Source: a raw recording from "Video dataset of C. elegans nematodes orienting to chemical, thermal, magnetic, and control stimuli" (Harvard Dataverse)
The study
The authors film groups of wild-type C. elegans under a USB microscope in six conditions and track animal centroids, to compare how worms move in chemical, thermal or magnetic gradients and in controls.

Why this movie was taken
It is one of many recordings, one per assay, and serves as a control for the chemotaxis and thermotaxis assays. Nominally 20-30 wild-type (N2) day-1 adults are placed together in a droplet at the centre of a 10 cm square of agar, with no applied stimulus. They can crawl away only once the droplet is absorbed; that time is not recorded. Single greyscale view, no fluorescent marker; worms are small bright curves that merge when clumped and may leave or re-enter the view. 360 frames, 5 s apart, about 30 min (inferred; no timestamps). Only the central ~36 mm is seen, roughly 56 µm/pixel (inferred). Body undulations are not resolved. Background subtraction dims fixed features and worms that stay put, and leaves dark halos around clumps. Fixed grid lines, scratches and dark crosses are taken to be plate features, reflections or pen marks of unknown meaning.

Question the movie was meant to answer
Without an applied stimulus, do worms leave the release point, when, and how are their movements distributed across directions?

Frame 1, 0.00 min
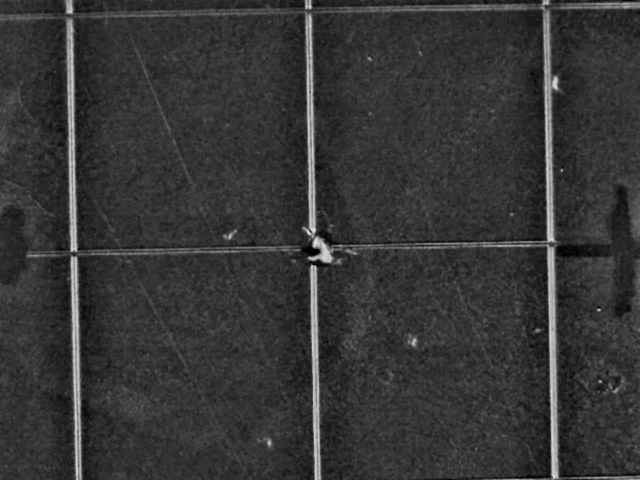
The system is a group of hermaphrodite-dominated wild-type *C. elegans*, nominally 20-30 day-1 adults about 1 mm long, each steering for itself on bare agar. A worm crawls by passing dorsoventral muscle bends along its body, driven by motor neurons, while a thin water film presses it to the surface. In other work, amphid sensory neurons and downstream interneurons adjust how often a worm reverses and turns, which biases its path along chemical or thermal gradients. Worms taken off food typically search locally with frequent turns, then make longer runs. With no stimulus applied here, the control asks when worms leave the release point and whether their headings favour any direction.

Most of the visible animals are still together at the release point, merged into a crescent-shaped mass roughly 2 mm across that cannot be counted. Droplet surface tension probably still holds some of them, though the liquid itself cannot be made out, and mutual contact could also contribute. Short, worm-sized bodies project from or lie beside the mass, so its edge may be starting to loosen. A few small isolated marks several millimetres away could be early leavers, but one frame cannot separate them from debris; only movement will.

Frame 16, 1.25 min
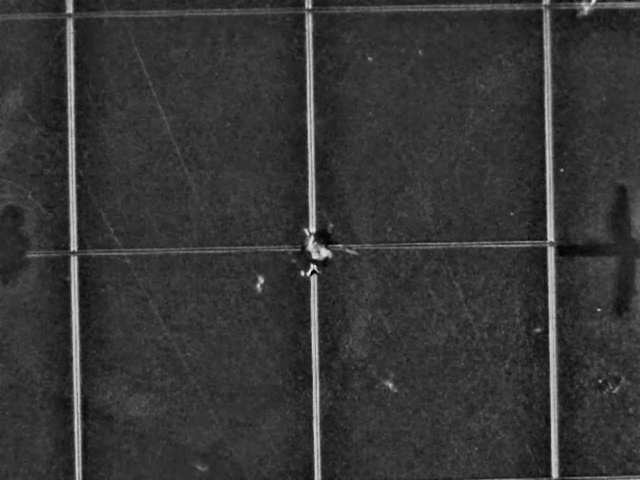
Most of the group is still held at the release point, but four of the isolated marks prove to be crawling worms, so some animals had already dispersed before filming began. The lower-right worm covers nearly 4 mm in about 40 s, roughly 0.1 mm/s and normal for crawling, then turns back sideways. Another, farther below, slows for about 20 s before moving outward again. The left-hand worm approaches to within about 2 mm of the mass by 0.92 min, then turns away down and left, ending nearly 4 mm from it. Such course changes fit local search off food, driven by reversals and turns, though body bends are not resolved. At the far upper right, one worm drops from view and one appears later, identity unknown.

The mass reshapes from crescent to compact to angular, so its worms are alive and pushing, probably still largely confined by liquid. From about 1.1 min a slender worm reaches out of its right side and seems to swing beneath it, lying at the lower edge by 1.25 min, perhaps about to escape. Several projections I read as loosening worms barely move, and may be plate marks.

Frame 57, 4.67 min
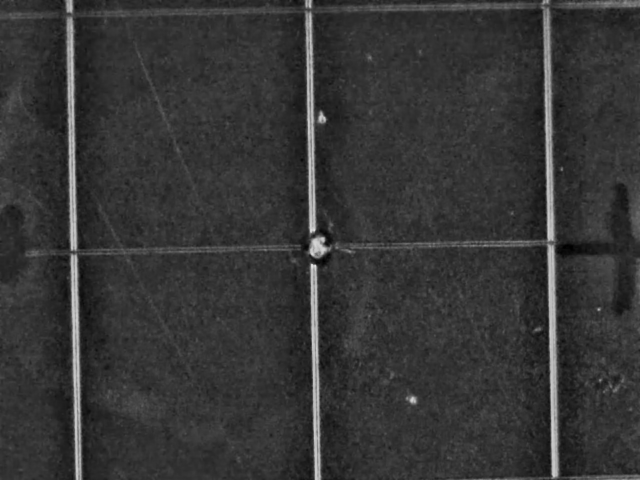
The release point loses and regains a worm before the group closes up. The body at the lower edge is clear of the mass on its left by 1.33 min, so this is the first escape seen on film. It meets the left-hand worm at about 1.5 min, where their identities are lost. One of the two then runs up and left at about 0.2 mm/s, while the other comes back, curls beside the left edge and merges with the mass at about 2.25 min. By 4.67 min the mass is compact and rounded. N2 carries the solitary *npr-1* allele [PMC5730589] and usually clumps little, so capillary confinement by liquid is the likelier cause, though unseen; the early escape shows that its hold is incomplete. The upper-left projection has also vanished, so it was probably a worm, whereas the streak on the right persists and is probably a plate mark.

Outside, the upper worm loiters about 8 mm above and left of the release point, doubling back before crossing rightward and curving down, as expected of local search with reversals and turns. Another turns leftward along the bottom and is lost after about 3.1 min, perhaps out of view. The lower-right worm stops by about 2.4 min and stays put for over two minutes as a compact spot, possibly coiled or resting; its cause is unclear. So few animals are free to reveal any directional preference.

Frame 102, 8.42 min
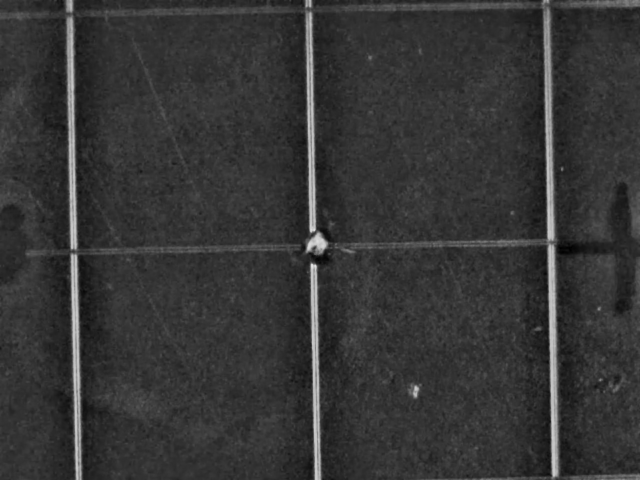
The group still does not disperse: no further worm is seen leaving the release point through 8.42 min. The packed animals are nonetheless active. Their mass shifts from rounded to arched to blocky to angular within the same roughly 2 mm area, with a short projection at its lower left by 8.42 min. Such reshaping without spreading is expected if swimming or pushing worms remain held by a liquid edge, and it argues against paralysis, although the liquid is still not visible.

The upper free worm abandons its approach to the group. It turns up and left, doubles back briefly toward the group at about 5.5 min, then runs left and up about 11 mm in 45 s. At roughly 0.25 mm/s this is sustained crawling, more like a long run than local search. It reaches the upper border at 6.42 min; a worm glimpsed there again at 6.67-6.83 min is probably the same animal skirting the edge of the view.

The lower-right worm holds its place until nearly 7 min, then creeps roughly half a body length, slightly nearer the group, and lengthens a little. It is therefore alive, and was perhaps pausing or turning on the spot.

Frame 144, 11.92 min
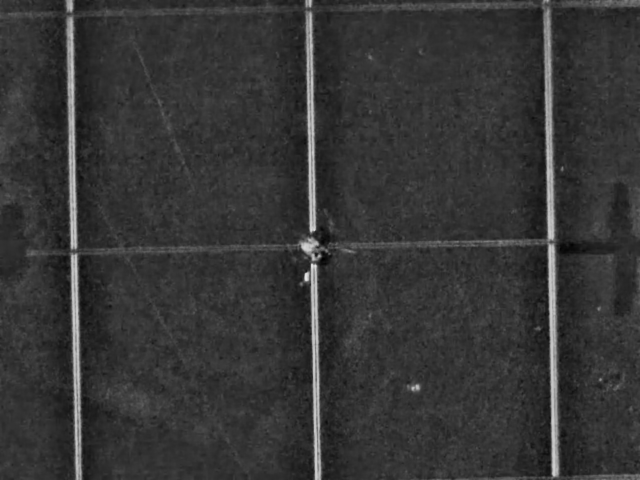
The group releases another worm at about 11.9 min, the first escape since the early one at about 1.3 min. A body reaches out of its lower edge at 11.83 min and 5 s later lies clear of the mass, nearly 2 mm below its centre, with a faint spot beside it. It can be seen emerging, so it came from the group rather than from outside the view.

The group loosens first. It remains compact, though changing shape, until about 10 min, then shifts left by a fraction of a millimetre and breaks into a denser left part with dimmer, gapped bodies at lower right. Absorption or evaporation has probably weakened the liquid's hold, letting worms grip the agar, although the liquid is unseen and background subtraction may exaggerate the gaps. A single exit shows no directional preference.

The lower-right worm changes outline and orientation but makes little net progress, so it is bending in place rather than dispersing.

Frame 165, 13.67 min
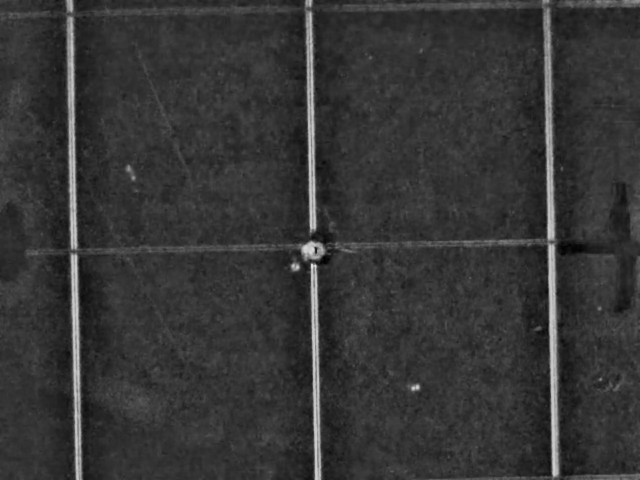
At least two worms are now free, having left separately rather than as a pair, and only one disperses. The first escapee lies about 4.5 mm below and left of the group at 12.17 min, while a second slips out of the left edge between about 12.1 and 12.3 min. The first turns up and left, slows at the grid line, then runs up and left, ending about 11 mm away. Its last leg, roughly 4.5 mm in 20 s, is fast but plausible for bare agar.

The second heads down, loops below the group and returns to within 1.5 mm, consistent with local search by turns and reversals. A third worm makes only an excursion: it stretches out at the lower right, lies clear of the mass for about 10-15 s around 13.1-13.25 min, then draws back in by 13.42 min. Its retreat and the group's re-rounding by 13.67 min suggest residual liquid or contact still keeps most worms together, so release is leaky rather than complete; the dark centre may be a subtraction artefact. The long-stationary lower-right worm stays put. The first lasting exits lean left, but are too few to show bias.

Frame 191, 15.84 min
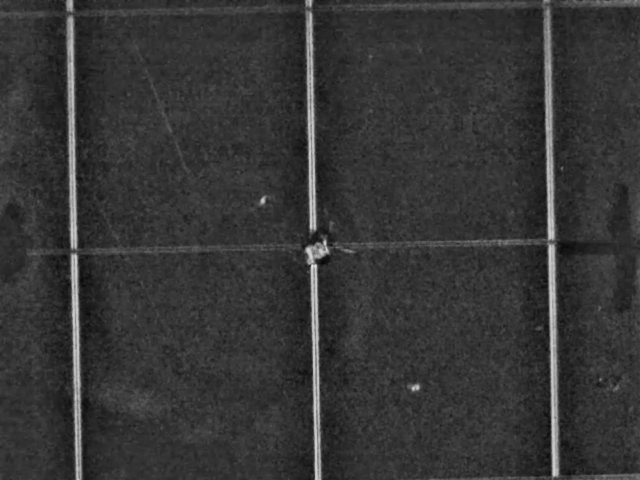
Both worms that escaped are now ranging over the agar, while the rest of the group stays confined: no new exit is seen in over two minutes. The worm that had looped near the group leaves it after 14.00 min, going left and then up, about 7 mm in 45 s (0.13-0.19 mm/s). It then lingers for about 45 s within a millimetre, curls into a compact, ring-like shape at 15.50 min, and sets off back to the right, about 4 mm from the group. That sequence resembles an omega turn, a deep ventral bend that reorients the worm, although the bend's side is unresolved.

The farther worm runs up nearly 4 mm, comes back a similar distance, slows, then moves left and is missing by 15.84 min, probably beyond the view. Such reorientations suit food search and argue against a steady heading.

The packed worms keep reshaping, ending angular with a slender body protruding at upper right, perhaps the next to emerge. The dark centre was transient. The lower-right worm remains in place.

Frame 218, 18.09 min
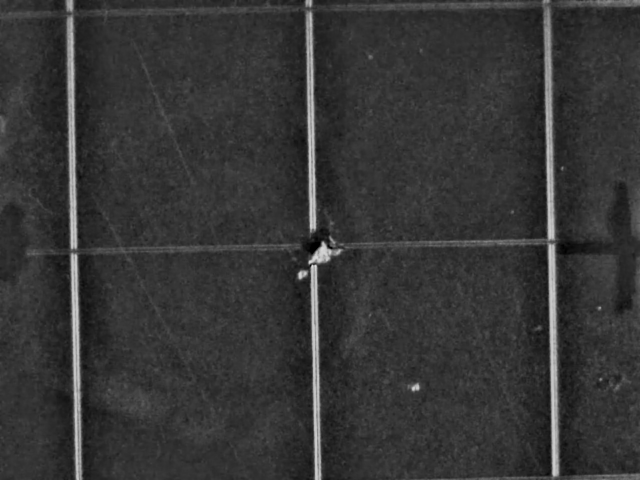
The free worm searches around the release point rather than dispersing. If the successive positions are one animal, it runs up and right about 3.5 mm, turns back, and sweeps down the group's left side, covering about 10 mm in 50 s (mostly 0.19-0.26 mm/s). It then slows, curves beneath the group to its right, comes back to the lower edge where it apparently touches the mass, and ends compact, less than 2 mm below and left. Tight returns joined by curved runs fit off-food search; its nearness could reflect chance looping or attraction to worms or residue. An exchange with a group member at the contact is possible, but there is no net new exit.

The group is still confined but deforming. The body protruding at upper right did not escape. From about 17.1 min worms push out on the right, and by 18.09 min the mass forms a wedge shifted lower right, vacating its upper left, perhaps as the liquid edge retreats unevenly. The right-hand streak I called a plate mark is gone after worms push across it, so it may have been a quiet worm, or a scrap they displaced. The lower-right worm stays put.

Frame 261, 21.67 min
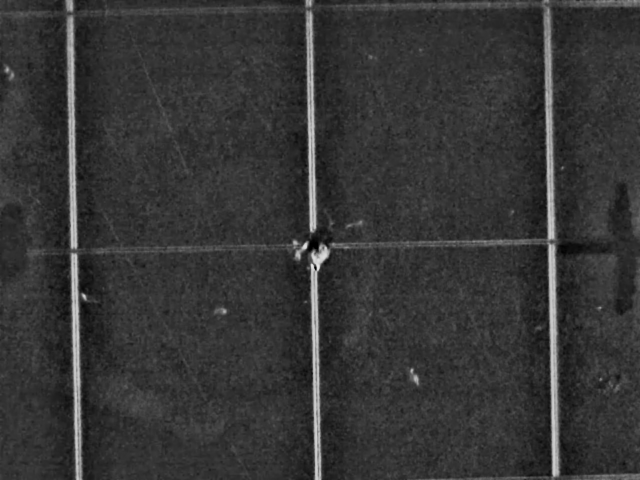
Release from the group now quickens into a series of departures. One is a false start: at 18.67 min a body lies just above the mass, but it curls and is back inside by about 19 min. Other worms then push out of the lower edge, and by 19.84 min three are free within about 4 mm on the left, where only one was clear of the group at 18.09 min. The three circle below and beside the group, one crossing beneath to its right at about 20.3 min. Bodies pushing out on the right from about 20.8 min yield a slender worm, clear at upper right by 21.6 min. At least three net exits is therefore a safe minimum. One or two bodies now straddle the left edge, probably including a circling worm that has come back round. Weakening liquid confinement remains the likeliest cause, though unseen.

Most escapees linger nearby, as expected of local search, while one probably runs left about 6 mm in 35 s (nearly 0.2 mm/s). A worm roaming at far upper left may be an earlier escapee returning. Exits still lean left, but now occur on other sides too.

The lower-right worm lengthens and shifts about half a body length, so it remains alive but hardly disperses.

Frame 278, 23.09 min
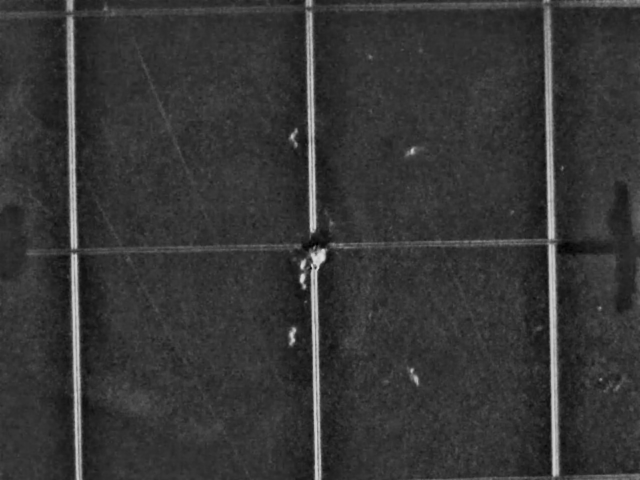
Worms keep leaving the release point, and the escapees now spread upward as well as left. The slender worm is joined at upper right by a second that emerges from the group by 21.75 min. One runs up and right nearly 8 mm in 55 s (about 0.14 mm/s), then turns back; the other climbs more slowly, ending about 6.5 mm above the group. The bodies at the left edge vanish meanwhile, having rejoined, left or become the second runner, so new exits cannot be counted exactly.

Others circle nearby. A third worm emerges at the top at about 22.25 min, loops above and left, and comes down toward the lower left edge by about 22.9 min, where one or two bodies lie at 23.09 min. The worm on the left crawls beneath the group and doubles back. Such runs with returns fit off-food search, with no shared heading, so the early leftward lean could be chance among very few worms. The far-left runner reaches the left border and disappears, probably beyond the view.

The remaining mass stays compact, presumably still held by residual liquid; the lower-right worm does not move.

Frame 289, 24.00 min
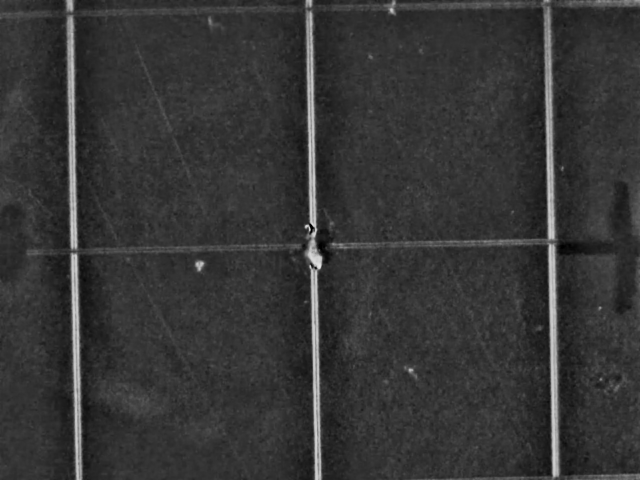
Two escapees now make sustained outward runs while a third stops short, and the rest stay at the release point. The upper-right worm barely advances until 23.25 min, then turns and runs upward at about 0.2 mm/s. The upper worm climbs up and left at about 0.14 mm/s, and both end roughly 14 mm from the group. The third worm swings up and left about 7 mm in 45 s, then stops and becomes compact about 6 mm left of the group, perhaps curling to reorient. Long runs are expected as turning declines with time off food, although in other work only about half of worms show a clear switch from local to long-range search [PMC12310198], and a minute of movement cannot show one here. Headings still diverge, but three worms cannot exclude a bias.

The bodies close to the group's lower left are gone by 23.67 min. At least one probably rejoined, so some departures are reversible. The mass then stretches upward, and a hooked body appears at its top by 24.00 min. It may be a worm emerging, though subtraction over the grid line distorts its outline. The lower-right worm rouses briefly from about 23.6 min, creeping roughly a third of a millimetre nearer the group as it changes posture.

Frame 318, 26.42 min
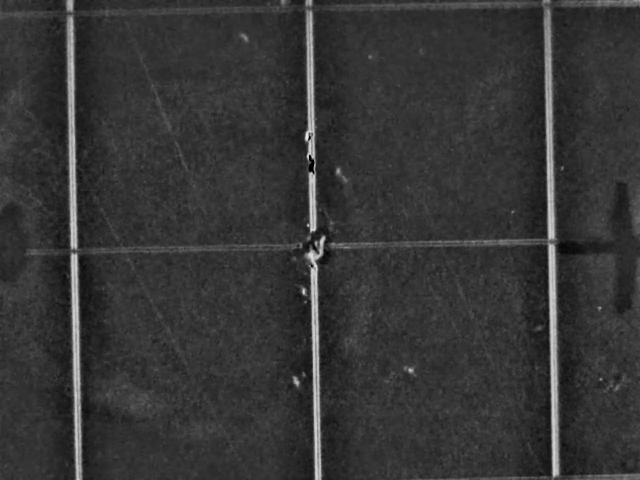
The held group is now breaking apart, with worms leaving upward, rightward and downward. The hooked body was indeed emerging: it clears the top by 24.84 min and resolves into two worms by 25.17 min. Another exits below and one appears about 3 mm to the right. At least three more worms are free by 26.42 min. What remains is no longer a rounded mass but a few slender, branching bodies, suggesting that too little liquid is left to hold them together, though absorption is still unseen.

Headings diverge. The right-hand worm runs down at nearly 0.2 mm/s and probably curves left beneath the group. The lower escapee curls into a ring near the grid line at 26.00 min and then seems to turn back, as in a reorienting turn. The left worm instead returns at about 0.18 mm/s and apparently touches the group, so contact with others is still possible. This scatter fits undirected off-food search and weakens the early leftward lean. The lower-right worm stays put.

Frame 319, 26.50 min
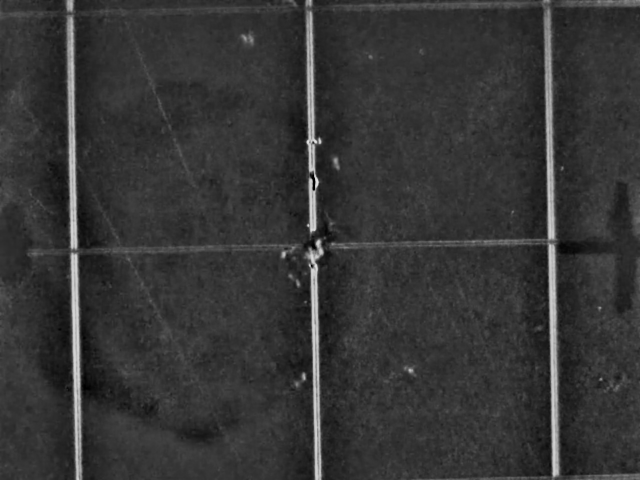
The breakup of the group continues, with a worm now lying about 1.5 mm left of the remaining bodies. A slender body was already reaching out of the left edge along the grid line some 10 s earlier, where the line partly hides it, so this is most likely that worm coming free rather than an animal arriving from outside. The left worm that touched the group was last seen near its upper left side, and could be involved, so it need not be a new exit.

The worm beneath the group crawls up and left about 0.7 mm (roughly 0.15 mm/s), continuing its apparent curve around the release point. The upper-right worm moves up and slightly left at a similar speed. The bodies still at the centre shorten and shift within the same small area, so they are actively bending, though still bunched together, perhaps in residual liquid.

The lower-right worm does not move. Broad shading at lower left contains no discernible worm and is probably a lighting change. These few headings, over 5 s, reveal no directional preference.

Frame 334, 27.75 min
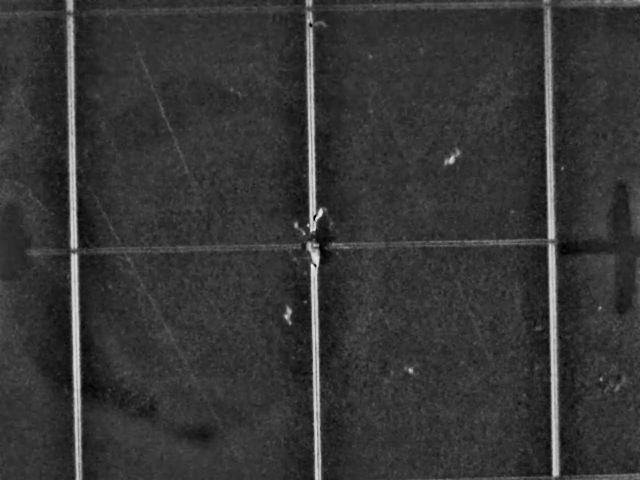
The breakup proves incomplete: what remains of the group is compact again by 27.17 min. The worm just left of it is gone by 26.6 min and probably rejoined. The worm beneath does not: it curves up the left side, passes over the top at 27.17 min and stands just above and right of the group from 27.25 min, so it circles the release point within about 1-2 mm without re-entering. The return to a compact mass weakens my earlier inference that too little liquid was left to hold the worms; contact or residual liquid could still do so. By 27.75 min two slender bodies project above the group on opposite sides: the right-hand one is most likely this circling worm, and the left-hand one is emerging from the mass.

The free worms scatter widely. If positions are linked correctly, one runs left and up about 9 mm in 50 s (0.18 mm/s). Another, probably turning back from above the group, runs right and then up, ending about 9 mm away. The topmost worm lingers until 27.17 min, then heads right. The lower worm turns locally, then heads back up toward the group. Outward runs mixed with returns and a close circuit still show no shared heading. The lower-right worm stays put.

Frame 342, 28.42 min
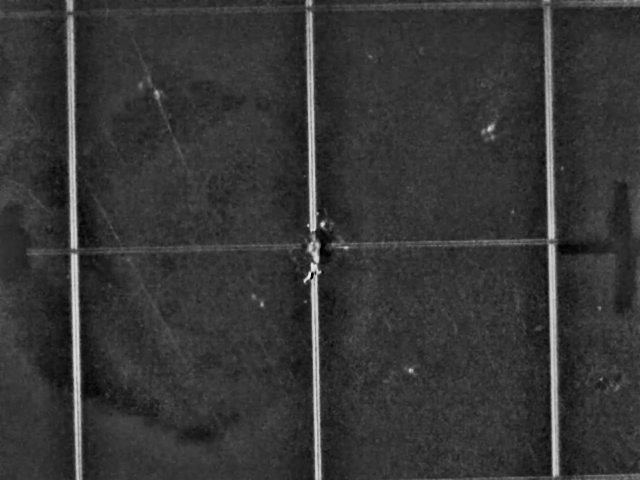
The group keeps losing worms while others hover at its edge, so release remains partial. The upper-left worm at 27.75 min gets away: if successive positions are linked correctly, it runs left, then curves down, covering about 7 mm at roughly 0.18 mm/s. The upper-right worm instead bends and draws back beside the group. A body appearing on the right at 28.42 min may be this worm or a neighbour emerging.

The lower worm returns to within 2 mm of the group but does not rejoin. It curls into a ring at 28.00 min, stays compact for about 20 s, then extends, possibly alongside another body. This suggests a reorientation, with contact or local cues perhaps prolonging its stay.

Farther out, the topmost worm leaves through the upper border, the upper-left worm crawls left at about 0.12 mm/s, and the right-hand worm pauses before turning downward. Headings remain mixed. The lower-right worm stays put.

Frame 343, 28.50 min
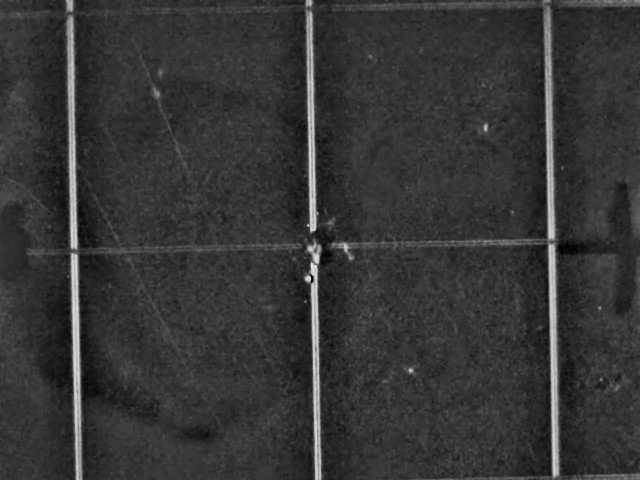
The group has at least one worm clearly outside it on the right, and the earlier doubt there is partly settled. About 2 mm from the mass, a small spot becomes a slender body about 1 mm long, directed down and right. It coexisted with the body above it at 28.42 min, so it is more likely a neighbour than that same worm. The upper body has faded to a faint trace and may have slipped back toward the group, although background subtraction could also hide it.

The lower worm turns compact again almost in place, consistent with another reorienting curl or with a companion leaving its side. The remaining mass becomes forked, so its worms still bend while bunched.

The far-right worm changes from a curved to a short, straighter outline and shifts up and left about 0.3 mm, so the downward turn I reported is not sustained. The worm below and left of the group is no longer distinct; 5 s is too short for it to leave the view. The lower-right worm stays put.

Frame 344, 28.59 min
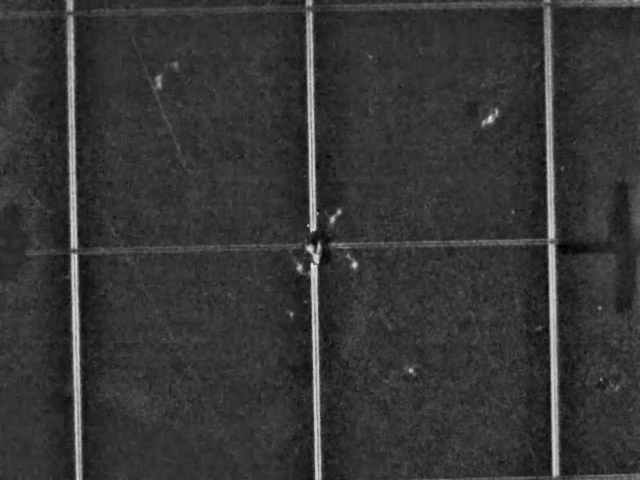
At least three worms are now clearly outside the group and separating from it on different sides. The upper-right worm reappears as a distinct body about 2 mm from the centre, slightly farther out than its faint trace, so my suggestion that it slipped back toward the group looks wrong. Its fading was probably due to background subtraction, since the broad shading at lower left clears at the same time. The right-hand worm continues down and right by about 0.6 mm (0.13 mm/s), confirming that it is crawling. The lower worm uncurls and extends up and left by about 0.8 mm, as expected of a run following a reorienting turn.

The far-right worm lengthens and advances up and right at a similar speed. A small spot below and left of the group may be the worm lost there 5 s ago.

The remaining worms keep their forked arrangement, so some are still bunched. Headings diverge, with no shared direction, and the lower-right worm stays put.

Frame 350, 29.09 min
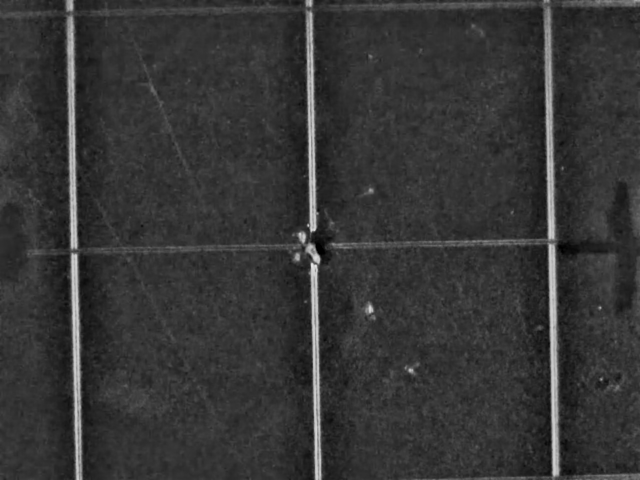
Dispersal and return now run side by side: two worms leave while two others probably come back to the group. The right-hand worm keeps crawling down and slightly right, about 3 mm at 0.1 mm/s. The upper-right worm advances about 2 mm, stalls in a compact shape for 5-10 s, then extends again, consistent with a brief reorientation.

The small spot below and left was indeed a worm. It appears to cross to the grid line, where subtraction outlines it sharply, and climb it at about 0.2 mm/s; it is probably the body now at the group's lower left. The lower worm's outward run was not sustained: it merges with or fades beside the left edge within 5 s. By 29.09 min another body stands at the upper left. Contact, local cues or chance looping could explain these returns.

The far-right worm curves up and left about 5 mm (0.17 mm/s). The upper-left field contains two worms over 2 mm apart before both fade. Headings remain mixed; the lower-right worm stays put.

